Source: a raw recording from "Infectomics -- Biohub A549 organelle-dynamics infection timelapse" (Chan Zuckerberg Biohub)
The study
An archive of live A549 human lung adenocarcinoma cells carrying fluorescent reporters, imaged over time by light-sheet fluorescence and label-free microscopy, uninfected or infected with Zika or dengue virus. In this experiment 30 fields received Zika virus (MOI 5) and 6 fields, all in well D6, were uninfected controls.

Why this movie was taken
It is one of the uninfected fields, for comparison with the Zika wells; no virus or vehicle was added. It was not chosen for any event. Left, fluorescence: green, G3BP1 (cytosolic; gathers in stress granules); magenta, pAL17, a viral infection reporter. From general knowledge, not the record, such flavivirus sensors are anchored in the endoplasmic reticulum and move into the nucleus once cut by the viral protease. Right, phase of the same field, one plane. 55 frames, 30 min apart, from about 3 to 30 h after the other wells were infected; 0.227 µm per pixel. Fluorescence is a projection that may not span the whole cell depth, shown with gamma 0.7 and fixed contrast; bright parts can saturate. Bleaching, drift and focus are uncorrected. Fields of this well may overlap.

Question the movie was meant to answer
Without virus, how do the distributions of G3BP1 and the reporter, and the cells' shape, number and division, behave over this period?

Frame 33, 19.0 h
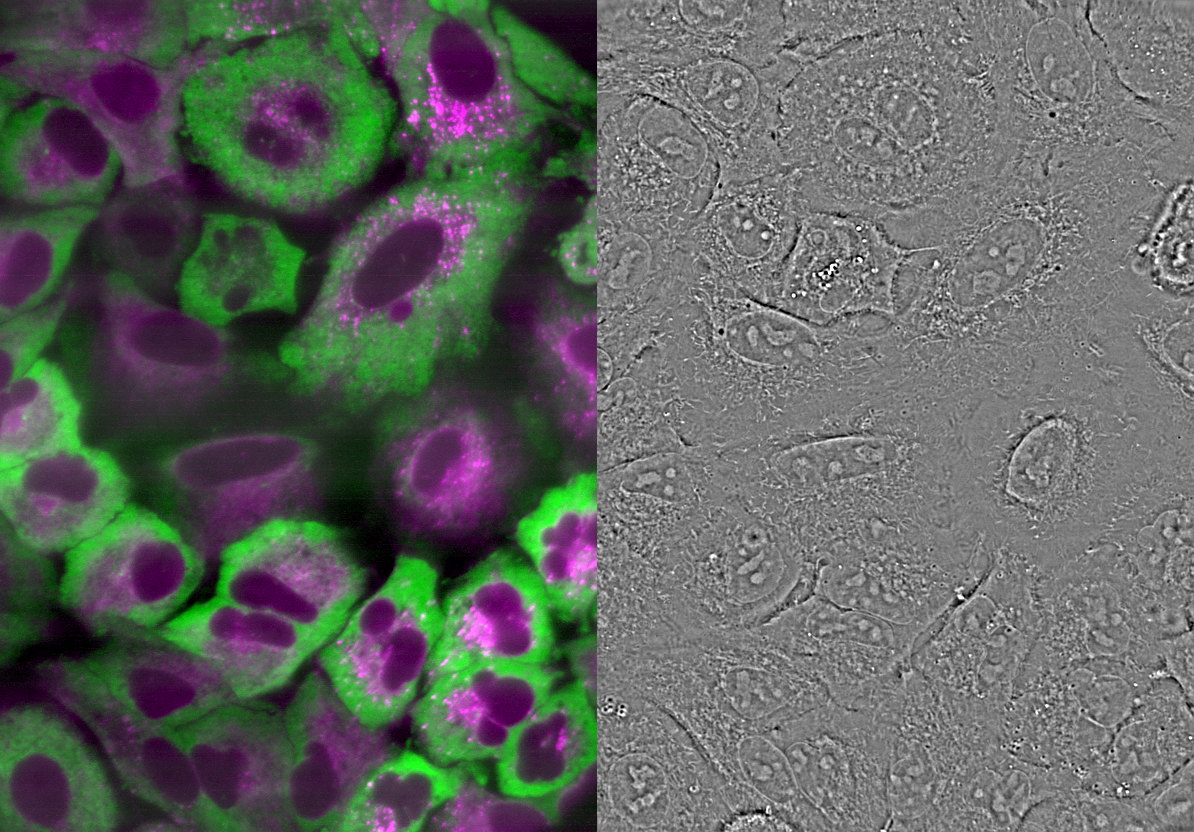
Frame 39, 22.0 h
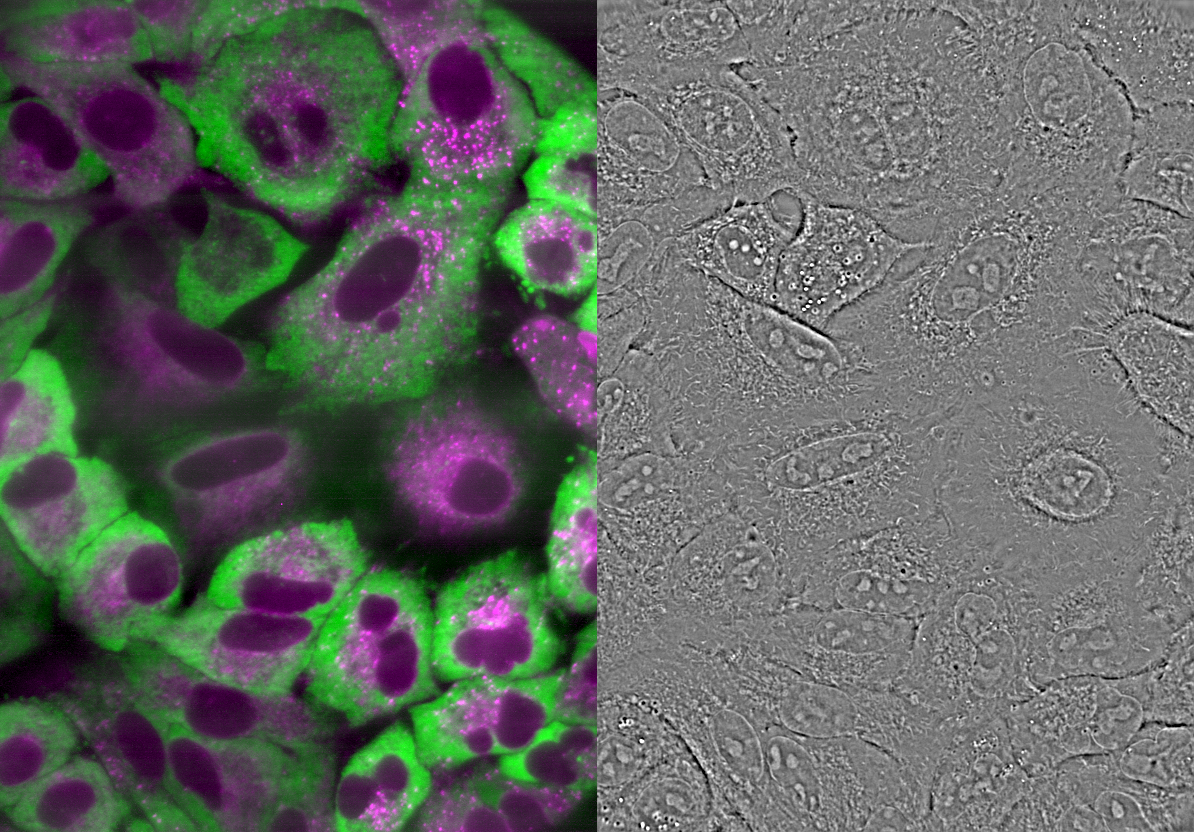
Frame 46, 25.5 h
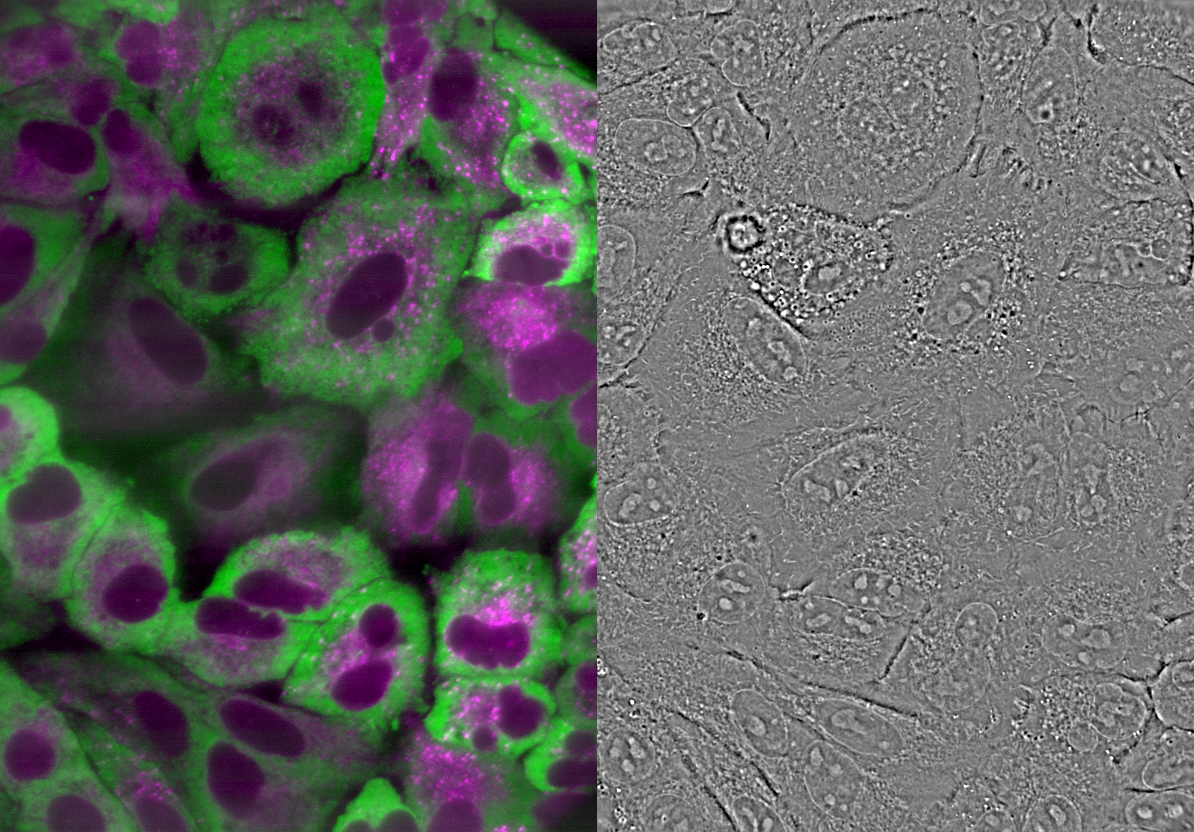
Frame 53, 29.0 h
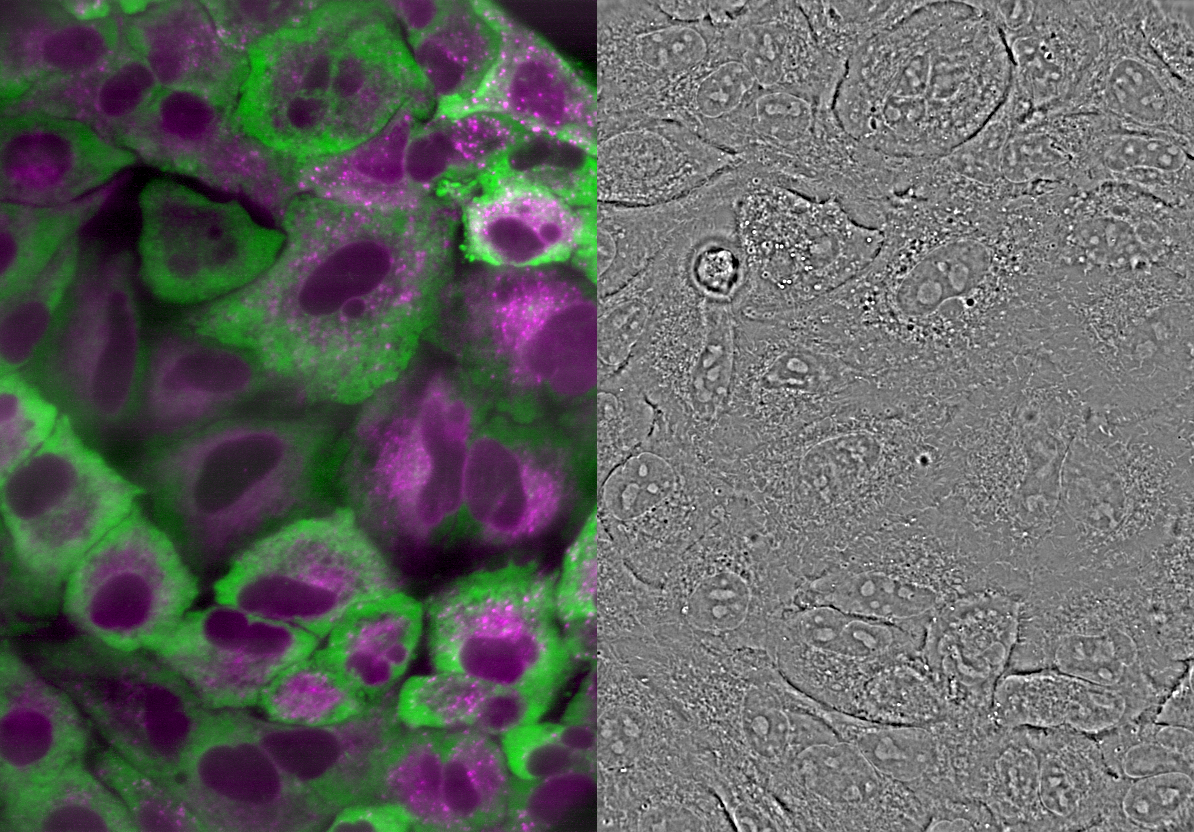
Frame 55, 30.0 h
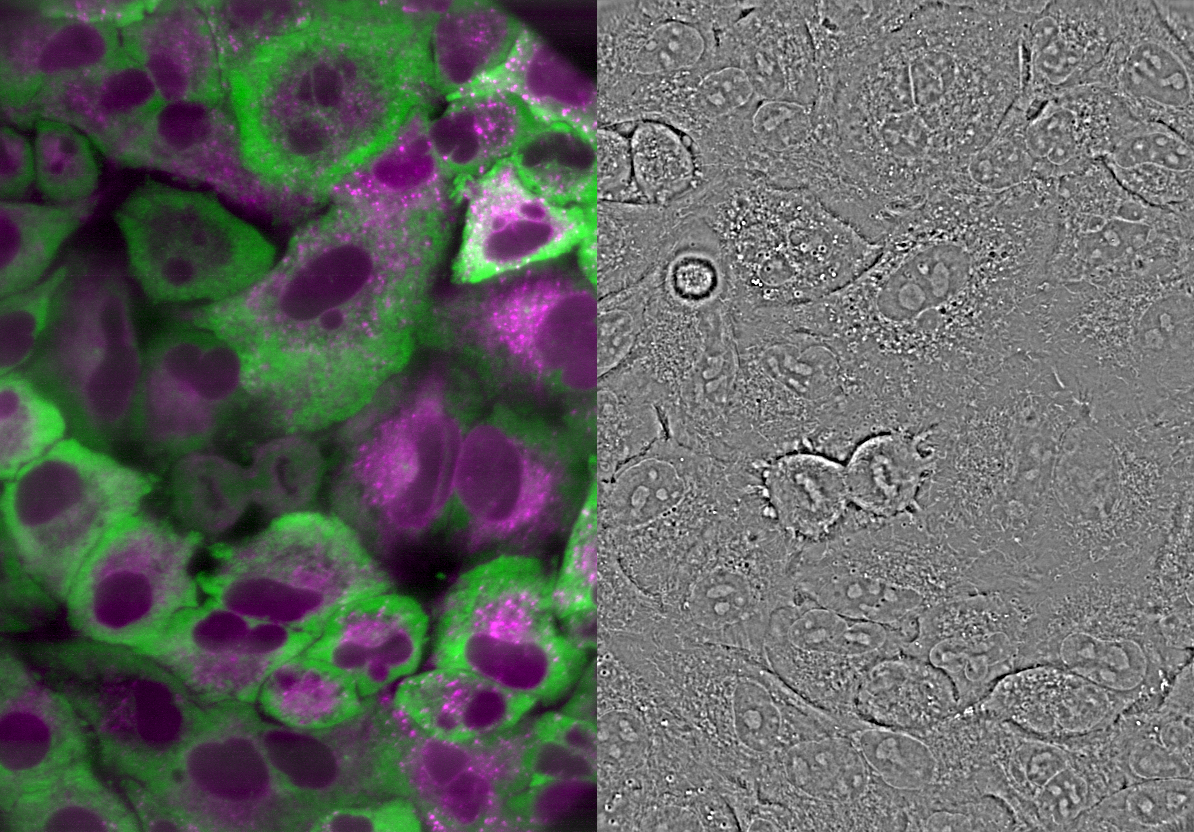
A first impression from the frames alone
One daughter of a multinucleate lineage shows almost no nuclear profile, suggesting very unequal chromosome partition. At 28.0 and 29.0 h this daughter has a G3BP1 rim and a pAL17-rich centre but no clear G3BP1-free nucleus; by 30.0 h only a small dark profile is visible near its upper-left margin. Its sister already has several profiles. The ancestor's division at 9.0-9.5 h was also unequal in daughter size. A near-anucleate or strongly hypoploid daughter would be a direct consequence of nuclear abnormality that the notes do not mention. However, the smaller daughter at 9.5-10.0 h was also masked by pAL17 and showed nuclei by 11.0 h, so delayed unmasking is a real alternative.

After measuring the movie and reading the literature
Daughter cell's nucleus is hidden, not missing
After a many-lobed cell divided, its smaller daughter seemed to lack a nucleus, but an overlapping recording of the same cell shows nucleus-like holes from about half an hour after division; whether it received less DNA than its sister cannot be told.

What cannot be tested comes first: no DNA label or z-stack was available, so neither chromosome share nor what lies above the nucleus was measured. This is one division of one cell.

A cell with two or three G3BP1-free profiles rounds up at 27.5 h and divides. Its smaller daughter (167 v 255 um2 at frame 51) is said to show almost no nucleus, suggesting it received few chromosomes.

The poor visibility is real. In frames 51, 53 and 54 the small daughter has a G3BP1 rim around a granular pAL17 centre, while its sister shows lobed nuclei.

Absence of a nucleus is not supported. Field D6_0008 overlaps this one and recorded the left 54-74% of the same daughter. After excluding the crop edge and trying three ellipse sizes, its deepest point at 28.5 h has 0.01 of the cytoplasmic G3BP1 level, as empty as the sister's nuclei. Both recordings show such a profile, at 0.10 or less, in 3 of 5 frames, with the same blurring at 29.0 h (0.16 in both). At 30.0 h pAL17 outlines two smooth lobes and phase an oval. A fixed DNA deficit alone would not come and go; partial cover by a perinuclear cluster in a thick, flattening cell would. That cover is inferred.

There is one precedent. The ancestor's small daughter after the 9.0 h division had 50 um2 of dark area at 10.5 h and 146 um2 at 11.0 h, and the ratio to its sister went from 0.41 to 1.33 in that half hour. Visible area is therefore a poor measure of chromosome share.

Several results go the other way. Among 11 other divisions, nearly all of about 22 daughters showed a clear nucleus within about 1 h of the last mitotic frame, and the precedent took 2 h; this daughter is still partly covered at 2.5 h, the slowest of those examined. Its strictly measured dark area is below its sister's in 5 of 5 frames, and 27 v 77 um2 at the end. A moderately hypoploid daughter therefore stays possible, at about 22%; a near-anucleate one is about 3%.

The projection could have produced the observation: it may not span the cell's depth, and display gamma and saturation favour bright cluster over dark nucleus. The archive's 3D phase or virtual nuclear stain could decide.

The record has no paper. The nearest work opened, PMC2289843, already shows unequal DNA inheritance, including nullisomies, in multipolar cancer-cell mitoses. Nothing new is established here.

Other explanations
1. Moderately unequal chromosome share (hypoploid but nucleate), about 22%; may coexist with masking. For: smaller daughter, multi-profile ancestor, slowest unmasking, strict dark area 0.35 of the sister's at 30 h (27 v 77 um2). Against: visible area is not DNA; in the 9.0 h pair the small/large ratio went from 0.41 to 1.33 in 30 min.
2. Near-anucleate daughter, about 3%. For: frames 51 and 53. Against: deep profiles in 3 of 5 frames in two recordings and two outlined lobes.
3. The dark lobes are vacuoles: low, not excluded without a DNA label. Against: pAL17 outline and phase oval resemble the sister's lobes.
4. Slow nuclear reassembly or expansion: possible, not separable here.

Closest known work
PMC2289843 (opened, passages): nearest known. Multipolar mitoses in human cancer and transformed cells give variable DNA content and frequent nullisomies in daughters. Same: unequal inheritance, as proposed here. Differs: DNA measured, multipolar; ours looks bipolar in one frame and has no DNA label. Left as new: nothing established.
Not opened, abstracts only: PMC6721694 (heat-induced multipolar divisions of polyploid cancer cells); PMC9957731 (asymmetric mitosis in polyploid giant cancer cells); PMC6051344 and PMC6505630 (micronuclear chromosomes mis-segregate at the next division; relevant only if our small profiles are micronuclei).

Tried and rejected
Dark-area ratio as a proxy for DNA share: rejected (0.41 to 1.33 in 30 min in the ancestor pair). First overlap measurement could have been contaminated at the wrapped crop edge; repeated with the edge excluded and three ellipse sizes, the frame 52 value stood. Loose thresholds in a check include organelle-rich cytoplasm and background; replaced by stricter ones. Phase did not resolve nucleoli in the small daughter at frames 51-53, but granular phase also hid the sister at frame 51. In a check row 1 missed its division and is not counted; rows 4 and 8 were completed from checks. A check failed on an import.

